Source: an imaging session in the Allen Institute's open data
# Motor cortex cells that grow active as a spout approaches and let go when water comes

A thirsty mouse waits while a water spout creeps toward its mouth at about a millimetre per second. In the upper layers of its motor cortex, more than half of the watched cells grow more active as the gap closes. Then a drop is released, and in about 0.4 s the strongest of them have lost half their signal, although the tongue is working as fast as before. When the spout stalls just short and the mouse licks it dry, the same cells stay on for about two seconds. They appear to belong to the effort of getting water, and hardly at all to drinking it.

The session was designed for something else. It was a brain–computer interface experiment, in which the mouse should learn to pull the spout in by activating one chosen neuron. But the threshold for moving the spout lay below that neuron's resting brightness, so the spout mostly came by itself. The result is an unplanned view of how motor cortex handles a slow, predictable approach to reward.

## The circuit and the experiment

Layer 2/3 of motor cortex receives input from sensory cortex, frontal cortex and thalamus. Its neurons excite one another and drive the deeper cells that project to brainstem and spinal cord, so it is well placed to link what an animal senses to what it is about to do. Its activity can also be trained. Daie and colleagues (2026, bioRxiv preprint) found that mice in this task raise the activity of a single "conditioned" neuron within tens of trials, while most neighbours change little.

Here a 13-week-old, head-fixed male mouse was imaged with a two-photon microscope, 150 µm deep in primary motor cortex, at 58 frames per second. The experimenter picked 50 cells, so fractions describe this sample only. Two mainly reported changes of focus, which leaves 48. The mouse carried a Cas9 transgene, but the records name no gene edit, calcium indicator, cell type or stage of training.

After 103 s of recording without a task came 139 trials in 27 minutes. Each began with a tone. The spout then advanced at a speed set by how far the conditioned neuron's fluorescence exceeded a threshold. If it covered 7 mm within 10 s, a lick released water. If not, it stopped, waited three seconds and withdrew.

Activity is given as a percentage change in fluorescence. The values are small, partly because they include background light from the surrounding tissue. In the first minute and a half of the task, 13 of the 50 cells dimmed one after another, by 31 to 81%, and most never fully recovered. No surge of calcium came first, so a shadow, perhaps from a small bleed or a bubble, is likelier than a wave of depolarisation. Cell responses below therefore come mainly from the 111 rewarded trials that followed the first twelve trials.

## 1. The conditioned neuron moved the spout largely by being bright

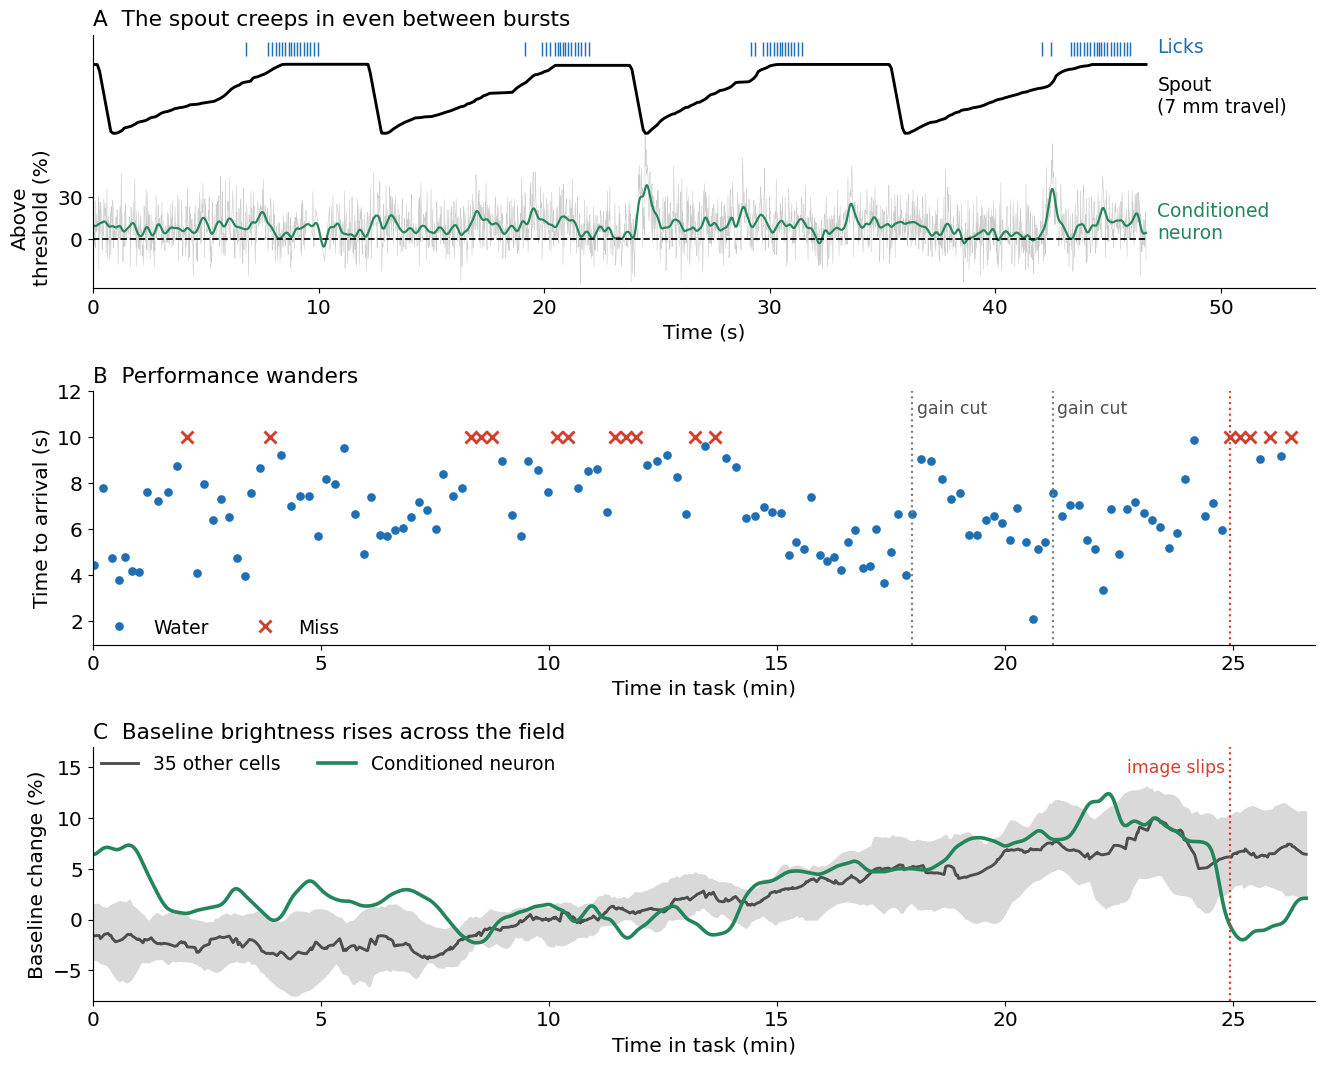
The mouse earned water on 122 of 139 trials, typically 6.7 s after the tone. That looks like skill, but the threshold (dashed in panel A) sat 13% below the neuron's median brightness before the task, whereas Daie and colleagues set it at that median. During the task the signal exceeded it in 73% of frames. Only a third of rewarded trials contained a large calcium transient in this cell, and the spout crept forward with or without one.

The timing of the neuron's activity added almost nothing. Shifted at random by up to 30 s and passed through the same rule, its signal would still have earned 122 rewards (95% range 116 to 128), about 0.3 s more slowly. Its activity from before the task would have won every trial at the starting settings. Even a featureless trace, made of the cell's slowly varying median plus photon noise, would have earned 121. That median includes some ongoing firing, and a stricter floor, the cell's lower quartile, earns about 73.

The mouse was attentive all the same. On every rewarded trial its tongue made contact before the spout had finished moving, typically a second before the water, with about 1.3 mm still to travel. For the animal, the task was close to Pavlovian: a tone, an approaching object, then water.

## 2. Half the cells grow active as the gap closes

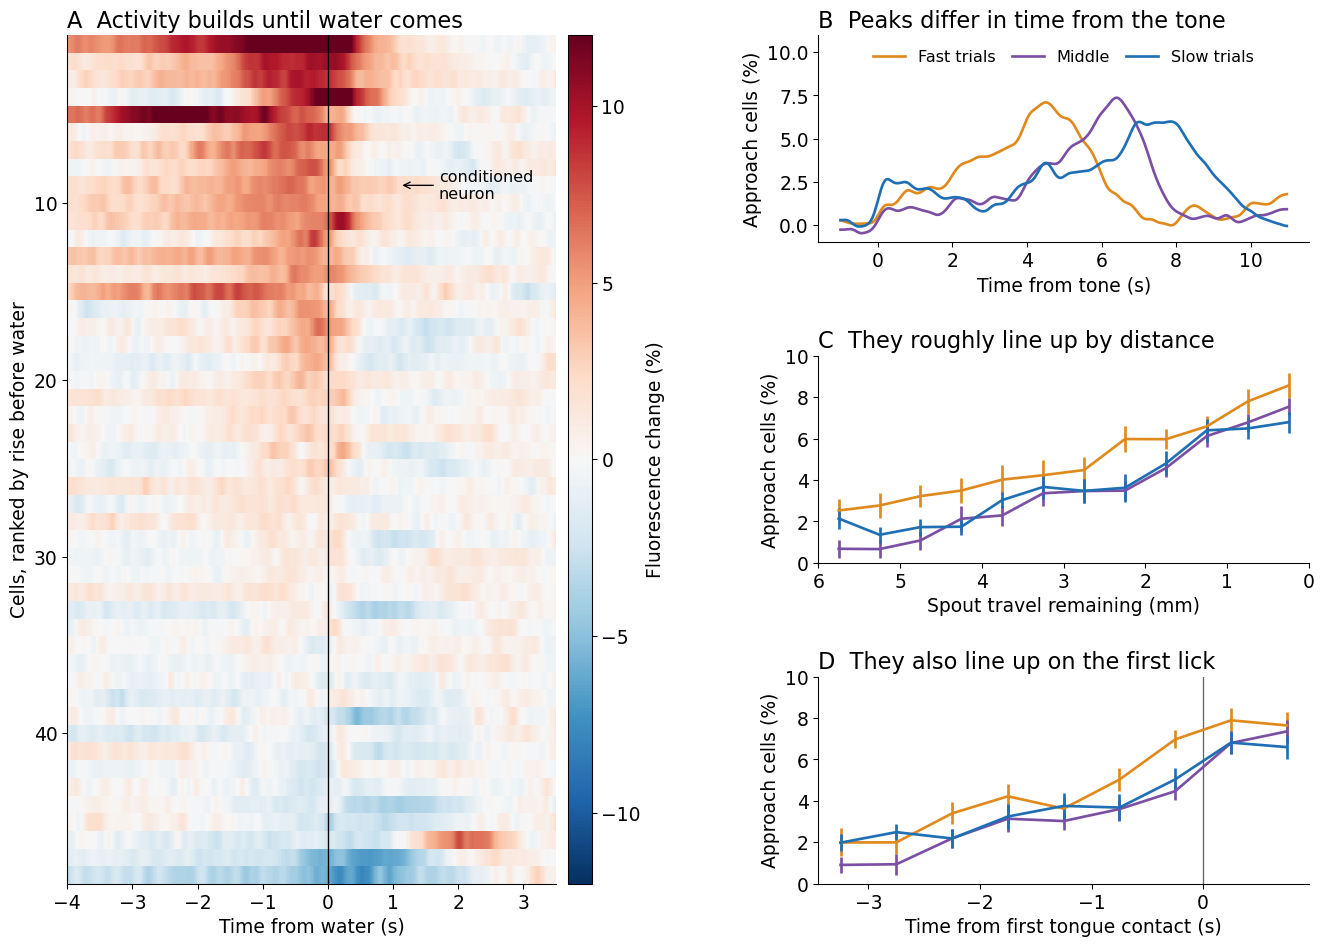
In the last second before water, 27 of the 48 cells were reliably brighter than before the tone, by a median of 5%, and five were dimmer. Each cell's response was nearly the same in odd and even trials (correlation across cells 0.94). The 15 strongest, leaving aside the conditioned neuron, rose by 7.4% on average. I call them approach cells.

They were not counting time from the tone. In fast, middling and slow trials, lasting about 5.1, 6.7 and 8.5 s, the approach cells peaked at different times but at the same place. On held-out trials, misses included, spout position explained 19% of the moment-to-moment variance in their mean activity. Time since the tone explained 8%, added nothing once position was known, and was the worse predictor for all 15 cells. On rewarded trials, however, time from the first lick did as well as position (about 20% each; panel D). The cells could be following either the spout or the coming movement.

The cells joined in at different stages. The earliest reached half their rise with more than 4 mm to go, and the latest with less than 1 mm. Their peaks ranged from about 2 s before the water to 0.2 s after it, in a largely repeatable order. The group had reached about 60% of its final level before the tongue first touched the spout, so contact cannot be what starts the climb.

Nearness alone did not decide their activity. On three of four trials in which the spout stalled 1.2 to 1.7 mm short and the mouse barely touched it, they stayed below 2%, against nearly 6% at that distance on rewarded trials. On two of four late trials in which it stayed at least 2 mm short, they became strongly active anyway. Fast trials also ran one to two percentage points higher over much of the path, perhaps because the conditioned neuron fluctuates with these cells and so speeds the spout.

The probable mechanism is that sensory evidence of the spout, from whiskers, smell or motor noise, feeds a growing readiness to act. The cells could be reporting that readiness, or movements such as tongue reaches that fall short. Only tongue contacts were measured here, so both remain open.

## 3. Water ends the activity while licking continues

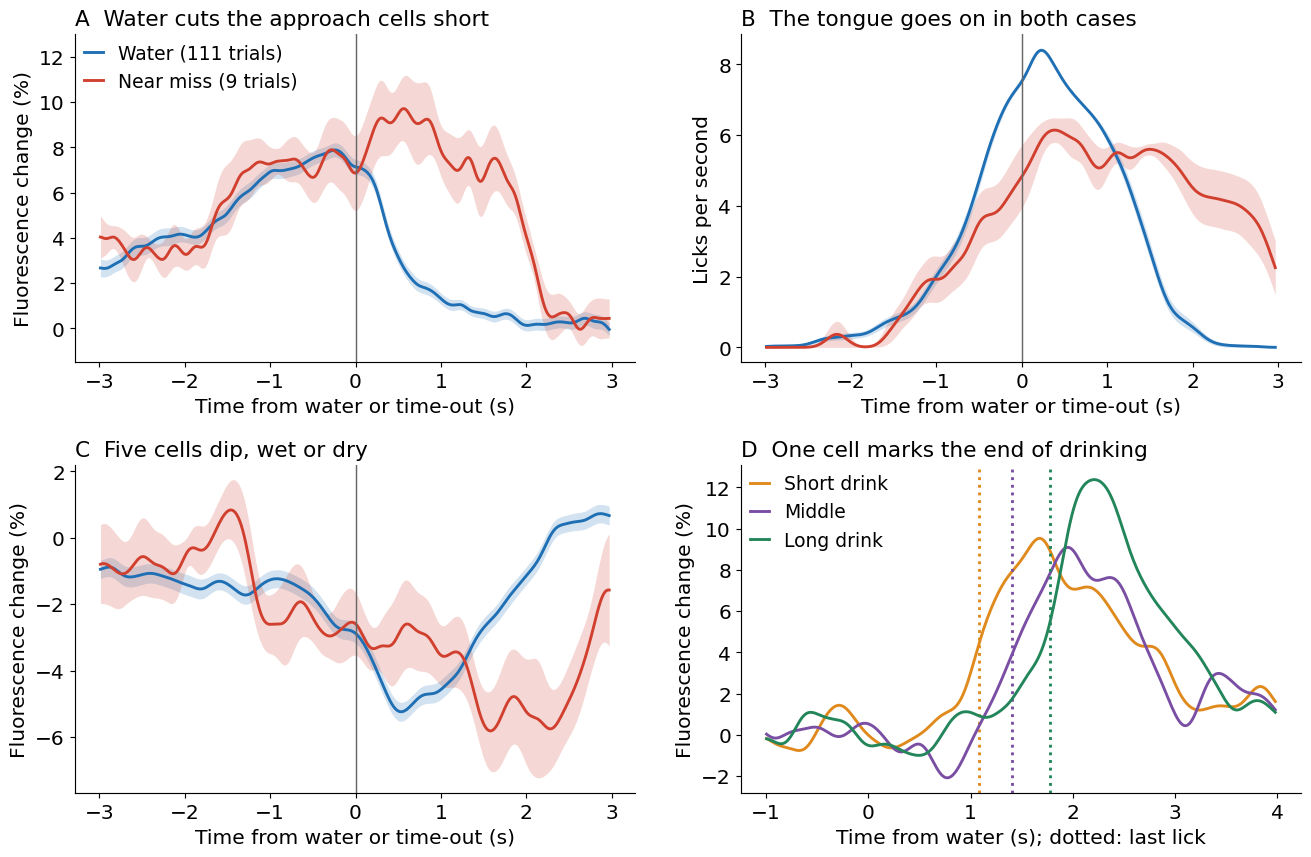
The approach cells stood 7.6% above their pre-tone level in the half second before water. One second after it they were at 1.4%. They fell on 95% of trials, and reached half their peak 0.39 s after the drop was released. Since calcium signals lag firing, the spiking probably stopped sooner. Across the whole sample, 30 of 48 cells fell at this moment and only two rose.

The tongue did not stop. It licked at 6.8 per second within bouts before the water and at 7.0 per second afterwards. In the 64 trials with the longest drinks, the contact rate a second after water was almost unchanged, yet the cells had dropped from 7.6% to 1.2%. Nor had the cells simply tired. Whether licking began 0.4, 0.9 or 1.6 s before the water, their signal halved between 0.36 and 0.43 s after it.

Nine near misses supply a natural control. On these trials time ran out with the spout 0.1 to 1.3 mm short, and the mouse kept licking it dry. The spout stopped moving, just as it does on a rewarded trial. The approach cells had climbed to the same level, 7.3%, and a second later they were still at 8.1%. Dry licking was slower at first, but by then the rates matched: 5.6 per second dry and 5.8 wet. All 15 cells were more active after near misses than after water, and every near miss exceeded the rewarded average (p < 0.001).

The activity faded after about two seconds, although on six of the nine trials the tongue kept going until the spout withdrew a second later. The abruptness of that fall in panel A is partly instrumental, because the microscope appears to have refocused at about that moment on five trials.

The brain does shift during licking, by a few micrometres on average and an estimated 12 µm on five near misses, but this explains little of the contrast. Cells that brighten with a given shift of focus and cells that dim with it showed the same pattern. With estimated motion and shared background removed, the cells stood at 6.4% after near misses and 1.5% after water. Fifteen cells with no approach response differed by only about one point.

One possible explanation is a handover. Aiming the tongue at a moving, uncertain target may need cortex, whereas rhythmic lapping can be run by the brainstem. Water, or the click of its valve, could also suppress these cells actively. Reward recruits VIP-expressing interneurons across the cortex, including motor areas (Szadai and colleagues, 2022, eLife), so a fast reward signal can reach this circuit. Those interneurons usually release pyramidal cells from inhibition, however, and would not by themselves predict a fall. A plainer possibility is that the mouse strains with its jaw or forelimbs until it tastes water, and then relaxes. Under any of these readings, lick rate alone is a poor description of what the cells do.

## 4. Other cells dip during licking, and one marks its end

A smaller group followed the act of licking more closely than its outcome. Ten cells were below their pre-tone level during drinking. The five clearest, the dip cells, fell by 4.5% with water and by 3.4% on near misses, where two of them carried most of the early dip. The group's dip ended soon after a drink and lasted longer when dry licking dragged on (panel C above). These cells may fire steadily between bouts and be inhibited during them. The dips survived correction for measured motion, although small dimmings are easily imitated by movement or background light, and three of the five cells lay in the shadow.

Eleven cells rose as a drink ended, several of them simply recovering from their dip. One, also shadowed, stood out. It stayed flat through the approach and most of the drink, then rose by about 10%, peaking half a second after the last lick. When drinks ended 1.08, 1.41 and 1.78 s after the water, it reached half its rise at 1.10, 1.48 and 1.82 s (panel D). It was therefore timed to the end of the bout, and not to a fixed delay after reward. Its response after dry bouts was inconsistent.

Neurons sensitive to the ends of licking bouts are known from rat medial frontal cortex, where they are a small minority (Horst and Laubach, 2013, Frontiers in Neuroscience). This one may accompany swallowing or closing the mouth, or may rebound when inhibition lifts. Together these cells divide a trial into three parts: reaching for water, taking it, and finishing.

## 5. The two groups were there before the task began

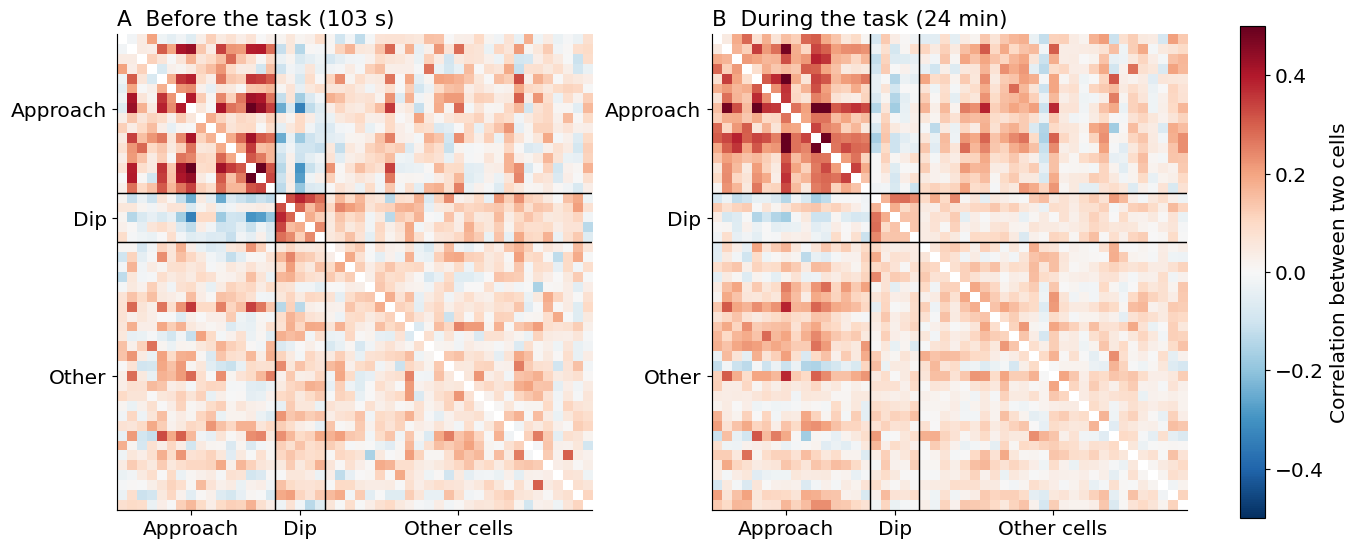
The approach cells and dip cells were defined only by their behaviour in trials. Yet they already formed separate groups in the 103 s recorded before the task. With focus changes discounted, pairs of approach cells had a mean correlation of 0.16 in that period, against 0.06 among cells in neither group (p < 0.001 against random groupings). Dip cells correlated with one another at 0.25, and with approach cells at −0.04.

The whole pattern of pairwise correlations before the task resembled that during it, with a correlation of 0.59. An equally short piece of the task matched the remainder at 0.78, so much of the structure was present in advance. Coupling among approach cells rose to 0.22 during the task, and some of them were only weakly tied to the group beforehand.

The conditioned neuron already moved with the approach cells before the task, at a correlation of 0.45 with their average. It was part of this ensemble before that day's rewards could have recruited it.

Recurrent connections or shared long-range inputs would both produce such groups, and earlier training may have shaped them. Behaviour was not logged before the task, so spontaneous mouth or body movements may also have engaged the same cells. Nearby cells share background light as well, which could inflate some of these correlations.

## 6. Large events are rare and do not carry the ramp

Large calcium transients, those clearing four times a cell's background fluctuation, occurred 1.4 times per minute in the median cell, with a range of 0.3 to 5.8. A typical one raised fluorescence by 29% and decayed with a time constant near half a second. The ten most active cells produced 45% of them. Up to one detection in ten could be noise, and single spikes were probably missed.

The task hardly changed their overall rate: on average 1.7 per cell per minute before it and 1.8 during it. In approach cells they came about three times as often just before water as before the tone, yet more than 90% of the rise remained without them. The ramp is thus probably built from modest changes in firing, in these cells and the fibres around them, with occasional bursts on top.

Thirteen cells also responded briskly at the start of a trial, reaching half their peak within 0.1 s of the tone, and ten of these later joined the approach. The tone comes just as the spout finishes withdrawing, so the response may not be purely auditory. It shrank from 3.9% to 2.6% between the first and last thirds of the session, a suggestive decline only (p = 0.08). The approach response did not adapt at all, measuring 7.2%, 7.6% and 7.6% in successive thirds.

## 7. The conditioned neuron showed no lasting gain

The conditioned neuron rose by 6.4% before water, ninth among the 48 cells. Some rise is guaranteed, because its own activity completes the spout's journey, but that accounts for only about two points. The rise did not grow: successive thirds of the session gave 6.4%, 7.0% and 5.4%.

Performance nonetheless traced something like a learning curve (first figure, panel B). Between minutes 8 and 14 the mouse missed 10 of 28 trials. It then won 62 in a row, even though the spout's gain was cut twice, by 28% in all. By late in that run the neuron's baseline had brightened by 9%. But 32 of the 35 other unshadowed cells brightened too, by a median of 7% across the 35 (panel C). This general brightening carried the mouse through the gain cuts: without it, the same signal would have won only 39 of the 62 trials.

The ending also shows how much brightness mattered. At minute 25 the image slipped sideways by about 4 µm, the neuron's signal dropped by 7%, and five of the last seven trials failed. Other cells brightened or dimmed in about equal numbers, as a displacement predicts.

The start of the winning run, however, owed more to this neuron. Around minute 14 its baseline stepped up by 4%, against 0.5% in the median other cell, and 21 of the next 22 trials would have been won without any general brightening. Its response over a fixed stretch of the spout's path climbed from 2.6% to 8.7%, the largest increase of any cell. But I chose those periods after seeing the performance, the increase only restored the 9.2% seen earlier, and about half of it was later lost. A brief, selective correction after a run of failures is possible. A lasting improvement is not evident.

A likely reason is that most rewards needed no extra activity from this neuron, so there was little to reinforce. This one session in one mouse therefore does not contradict the rapid learning reported by Daie and colleagues. It does suggest a starting point for such learning, which I offer as a guess. A neuron that becomes more active as the spout nears, and whose activity in turn draws the spout nearer, sits in a positive feedback loop that water then breaks. With a more demanding threshold, a mouse might learn by strengthening the entry into that existing loop.

